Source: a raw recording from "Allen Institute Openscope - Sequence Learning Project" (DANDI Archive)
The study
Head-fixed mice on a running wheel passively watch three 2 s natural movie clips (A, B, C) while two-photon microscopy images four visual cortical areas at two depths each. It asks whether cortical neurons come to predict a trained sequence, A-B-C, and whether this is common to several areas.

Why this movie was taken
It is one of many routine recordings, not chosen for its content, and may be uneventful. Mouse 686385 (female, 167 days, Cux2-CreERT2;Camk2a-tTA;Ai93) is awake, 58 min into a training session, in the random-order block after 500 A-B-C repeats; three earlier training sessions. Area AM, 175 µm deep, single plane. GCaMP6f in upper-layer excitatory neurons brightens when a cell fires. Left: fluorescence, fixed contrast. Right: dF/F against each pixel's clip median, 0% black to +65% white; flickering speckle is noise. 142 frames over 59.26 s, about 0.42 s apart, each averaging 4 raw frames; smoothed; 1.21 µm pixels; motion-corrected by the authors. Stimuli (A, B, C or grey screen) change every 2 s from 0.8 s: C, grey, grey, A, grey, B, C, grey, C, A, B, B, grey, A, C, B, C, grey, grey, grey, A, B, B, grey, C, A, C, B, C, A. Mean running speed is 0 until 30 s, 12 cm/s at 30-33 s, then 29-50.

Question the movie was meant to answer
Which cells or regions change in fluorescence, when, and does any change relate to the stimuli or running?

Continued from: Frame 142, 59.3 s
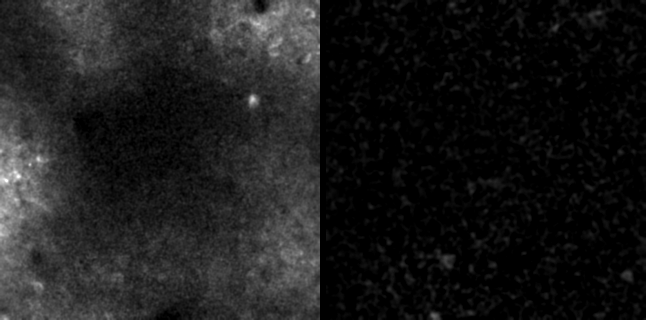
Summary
In layer 2/3 of AM, excitatory neurons admit calcium when they spike, and GCaMP6f reports its rise and clearance. Activity was sparse throughout: a few neurons fired briefly in turn while most stayed near baseline. Two neurons were locked to clips. One fired late in every B, at rest and while running (peaks at 12.6, 22.7, 24.8, 32.8, 44.6, 46.7 and 56.7 s), and at no other time. Another fired about 0.8-1.0 s into every complete A (7.6, 19.8, 27.7, 41.6 and 51.7 s), and weakly late in two B clips.

One much brighter neuron dominated the resting half. It was already declining at 0 s, cleared by about 6 s, then burst at about 17.7, 21.4 and 28.6-29.0 s. In those three bursts calcium also appeared in processes, probably dendrites, and left them before the soma. After clearing to a residue by 32.4 s it showed no further burst.

Larger groups were brief and irregular: a staggered burst at 7.6-8.0 s, one through B at 31.5-32.8 s as running began, and the most synchronous, with a 5% lift across the field, at 41.2-41.6 s in A. Running, which began between 30 and 33 s, did not raise the general level of activity.

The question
Largely answered for this minute. Compact somata changed more than whole regions. The late-B neuron responded 1.4-2.0 s into seven of seven B clips, and the mid-A neuron in five of five complete A clips, each at one fixed site. With clip labels shuffled, a site anywhere in the field that responded so consistently appeared in only about 0.2% (B) and 1% (A) of shuffles. A soma near the upper edge fired about 1.0-1.4 s into at least four B clips, ahead of the late-B neuron. No site responded in every C or every grey. The bright neuron's bursts follow no one clip and stop around running onset, a single transition that cannot show cause. Apart from it, active sites were about as frequent before 30 s as after 33 s (0.7 and 0.8 per frame). The movie cannot test sequence prediction: these cells' responses before training are not shown, and one minute offers few repeats.

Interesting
1. The bright neuron's strong bursts all began at rest, and its resting fluorescence is unusually high. Running might suppress it: in AM, activity during visual stimuli falls on average as running speed rises [PMC8967903]. It might instead be a sensor-rich or unhealthy cell. Low confidence. Test across many rest-run transitions in the full session, with baseline fluorescence and pupil size; patch the cell to check its health.

2. Its probable dendrites filled and then cleared before the soma in three bursts. Within one frame they lost three-quarters or more of their signal, while the unclipped rim of the soma lost about a fifth to a half. Back-propagating spikes and faster clearance from thin branches fit. I am confident of the order, moderately of the mechanism. Test with faster, unclipped imaging and somatic recording.

3. The most synchronous group (41.2 s) followed 6 s of grey, while A after C at 50.8 s evoked no such group, although the mid-A neuron fired in both. Relief from adaptation could raise the population response without changing which cell follows the image. Low confidence from one trial. Fixed outlines stayed matched, so a depth shift is a less likely cause. Test by varying grey duration before A, separating rest from running.

